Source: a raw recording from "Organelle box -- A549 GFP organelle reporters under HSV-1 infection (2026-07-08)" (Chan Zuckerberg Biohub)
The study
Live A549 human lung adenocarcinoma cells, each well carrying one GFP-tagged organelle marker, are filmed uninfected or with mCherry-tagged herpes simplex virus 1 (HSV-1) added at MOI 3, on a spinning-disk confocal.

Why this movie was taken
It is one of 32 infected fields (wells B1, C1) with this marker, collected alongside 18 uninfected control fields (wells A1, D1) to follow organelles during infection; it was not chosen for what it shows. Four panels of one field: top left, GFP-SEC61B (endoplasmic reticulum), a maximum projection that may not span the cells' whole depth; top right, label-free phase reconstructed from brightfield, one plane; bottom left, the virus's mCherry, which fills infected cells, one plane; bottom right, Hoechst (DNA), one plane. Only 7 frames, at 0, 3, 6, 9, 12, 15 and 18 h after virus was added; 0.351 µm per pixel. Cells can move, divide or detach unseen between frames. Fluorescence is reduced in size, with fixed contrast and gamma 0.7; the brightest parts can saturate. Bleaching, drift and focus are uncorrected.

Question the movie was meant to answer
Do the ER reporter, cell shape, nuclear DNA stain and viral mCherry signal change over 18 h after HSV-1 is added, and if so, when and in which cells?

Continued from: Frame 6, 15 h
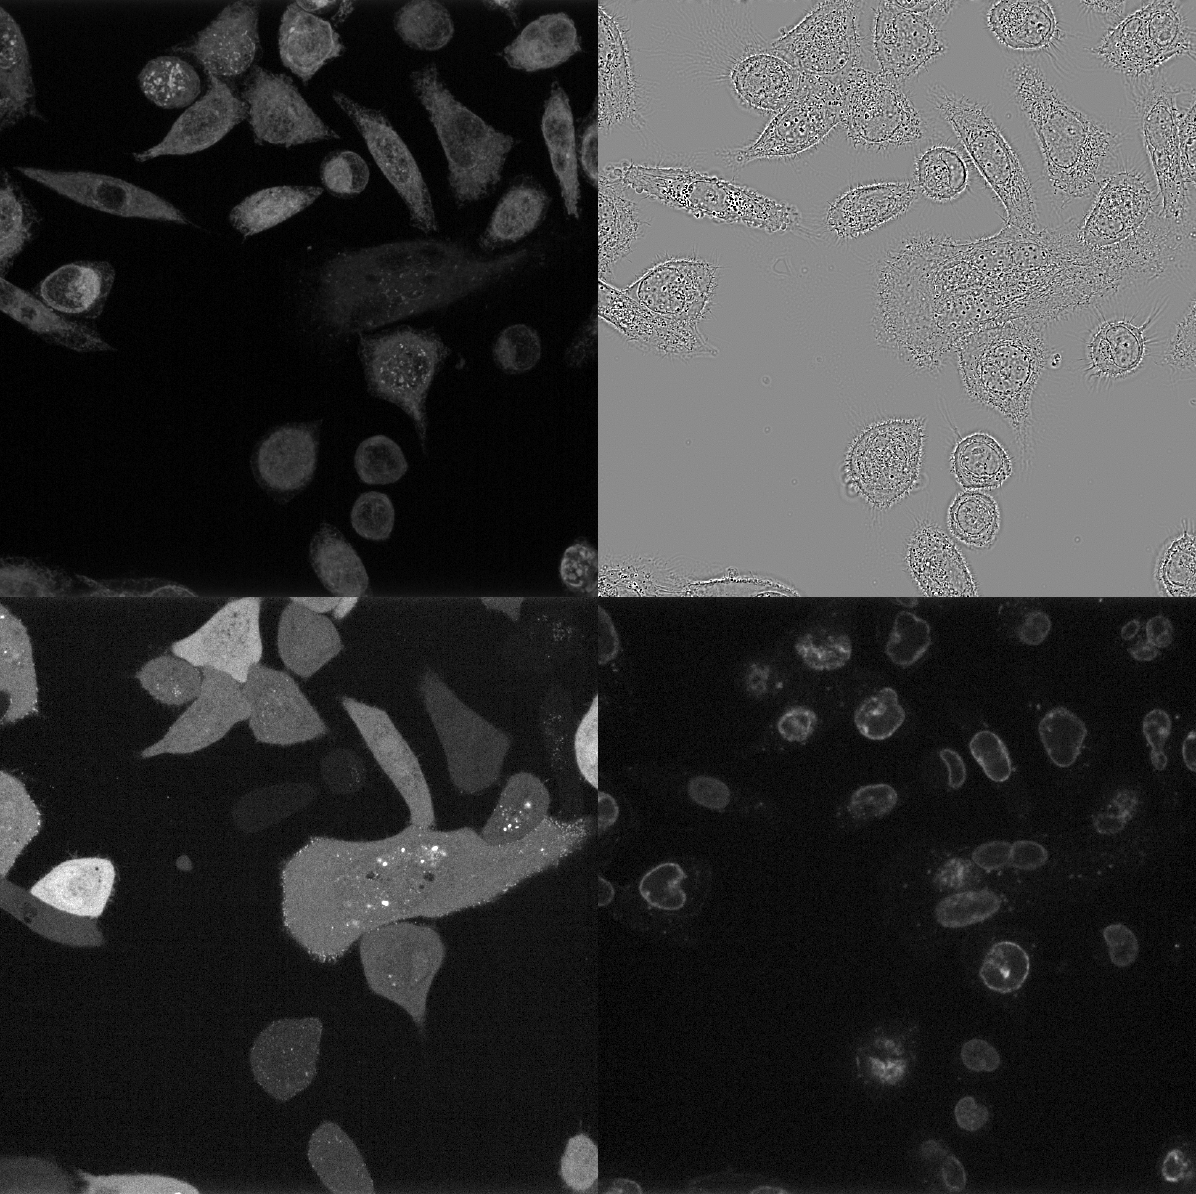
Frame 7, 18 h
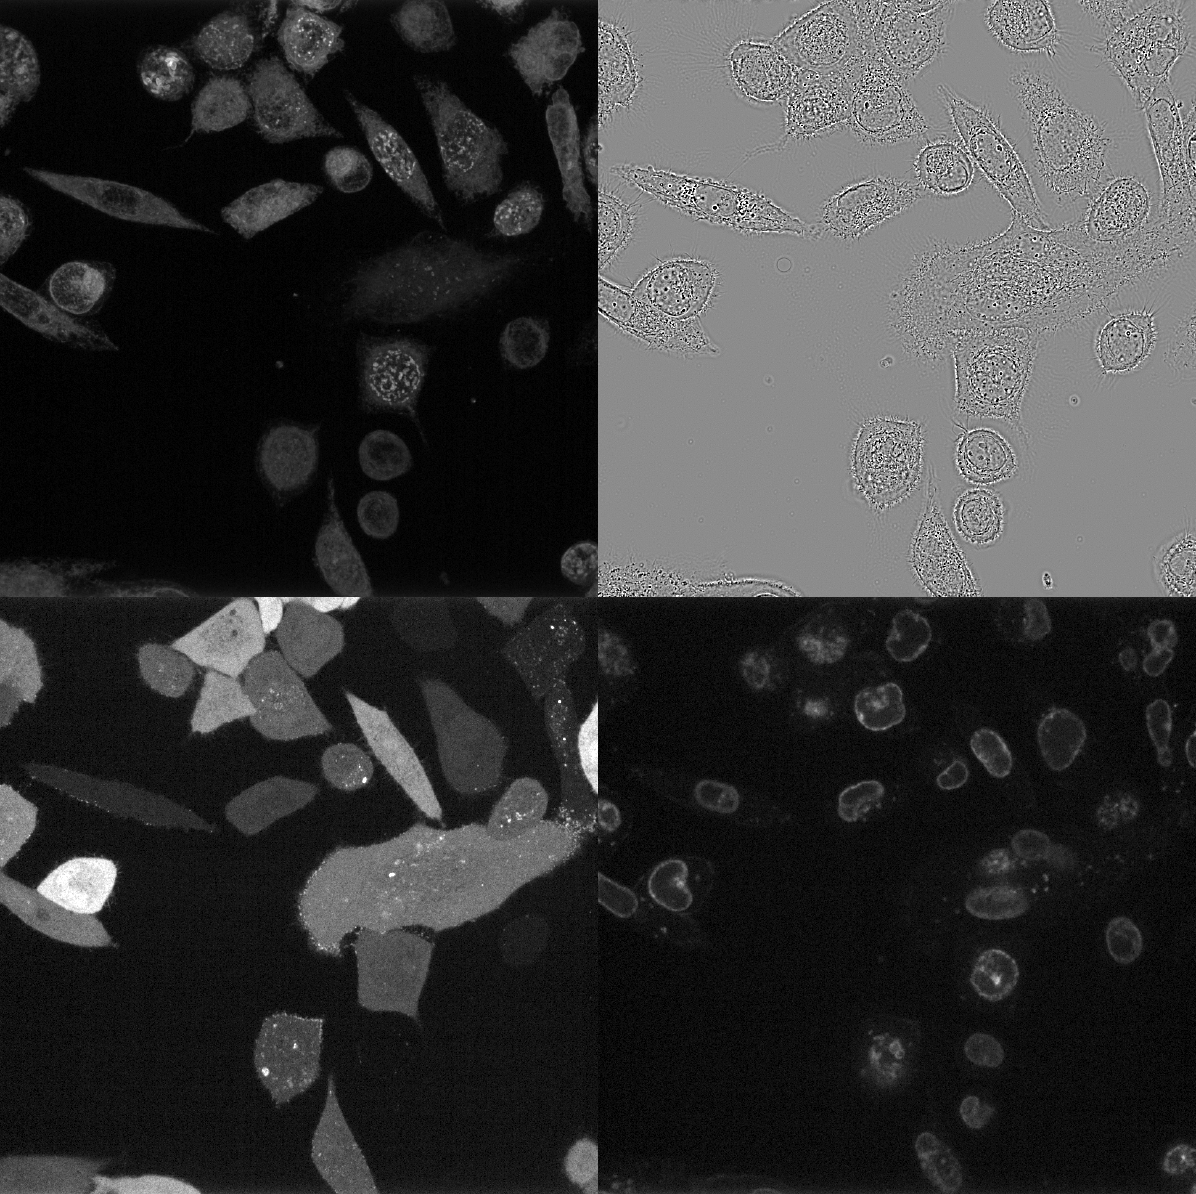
The late remodelling of ER or nuclear membrane is spreading. In the large wedge cell, SEC61B foci have multiplied into a dense patchwork over the nucleus, and similar foci now mark the slender spindle and the broad polygonal cell above the multinucleate cell, the small rounded cell beside it, and another cell at the top. All are mCherry-positive, but the polygonal cell is dim while the brightest cell keeps its single SEC61B patch, so foci do not simply follow reporter level. Uninfected interphase cells show no such foci. Their confinement to the nuclear outline favours folded nuclear membrane, which herpesviruses are known to induce (PMC4181793), though ER clustered above the nucleus remains possible. The polygonal cell's nucleus was rim-enriched from 12 h, so chromatin changes can precede foci by hours.

Viral expression has reached the bipolar cell, whose Hoechst is now rim-enriched while SEC61B shows no foci; it was therefore not a safe uninfected comparison at 15 h. Faint mCherry also appears in a round cell at the right and a flat cell at the top. The two small round cells remain mCherry-negative, with evenly stained nuclei and no SEC61B foci.

The large wedge and multinucleate cells have partly separated, leaving mCherry-bearing patches at the corners of their contact, probably retraction remnants. Most infected cells remain attached, with no obvious wave of lysis.

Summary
HSV-1 expresses its genes and replicates its DNA in the nucleus, and makes its glycoproteins at the ER that SEC61B marks. Here A549 cells stopped spreading by 3 h and many flat cells had contracted by 6 h, when only a few had detectable viral mCherry; uninfected fields kept spreading. Expression then spread asynchronously: about a dozen more cells by 9 h, further cells through 12-15 h, and the bipolar cell and two others only at 18 h. Dose, entry time and host-cell state could set this stagger; the latest cells may even have been infected by progeny virus.

From 12 h, infected nuclei developed rim-enriched Hoechst, consistent with replication compartments displacing chromatin. SEC61B foci appeared over some nuclei at 15 h and spread by 18 h, suggesting late remodelling of nuclear membrane or overlying ER. Nuclear number barely rose, with one division seen after 0 h, whereas it grew by over half in uninfected fields. Several rounded cells respread, and most infected cells stayed attached, so productive expression did not visibly end in mass lysis by 18 h.

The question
Taken with uninfected fields, this movie answers it largely. Viral mCherry is absent at 0-3 h, first seen at 6 h, then rises cell by cell until most cells are positive at 18 h. Cell shape changes by 6 h, usually before mCherry: covered area falls by about a quarter, and by about 40% at 18 h, while three uninfected fields gain area throughout the first 15 h. Contraction therefore goes with virus exposure rather than imaging, though single cells partly reverse it. Hoechst rim enrichment is suggestive at 9 h but exceeds uninfected fields only from 12 h, reaching about half of measured nuclei at 15-18 h against 9-15% there; one-plane focus and bleaching make its intensity unreliable. SEC61B shows foci only at 15-18 h, in a subset of mCherry-positive cells and in no uninfected interphase cell. Its mean signal also falls by about a third, against about a fifth in uninfected fields, so bleaching explains part; lost host protein synthesis may explain the rest. The two small round negative cells show neither foci nor chromatin rims.

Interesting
1. SEC61B foci do not scale with mCherry: the dim polygonal cell has them at 18 h, while the brightest cell keeps one patch. They may reflect infection stage or nuclear-membrane folding during capsid egress. I am confident of the foci, which recur in two other infected fields, but not of their structure. Confocal stacks with lamin and UL31/UL34 staining, or correlative electron microscopy, would test this, as would an egress mutant.

2. Probable daughters seem to match in infection timing. The upper-right pair, born between 6 and 9 h, both show faint mCherry with puncta by 15 h, while the two small round cells, the pair already dividing at 0 h, both remain negative. In other work, mitosis slows or stops expression from viral genomes in most dividing infected cells (PMC5676043), which could also delay daughters; shared host state or virus inheritance could contribute. Confidence is low; frequent imaging with lineage tracking would test it.

3. In that upper-right pair, mCherry puncta are visible at 15 h when diffuse signal is barely detectable. The cells may have taken up mCherry-bearing debris rather than made the protein. Confidence is low to moderate; lysosome staining, and mixing infected donors with marked, virus-resistant recipients, would test it.

4. The SEC61B-poor multinucleate cell at least doubled its SEC61B signal as mCherry appeared between 6 and 9 h, then held it while mCherry rose about fivefold, so reporter bleed-through is unlikely. Infection may have activated the reporter's promoter, or retraction may have thickened the cell. Confidence is moderate in the rise and low in its cause; reporter mRNA measurements would test it.

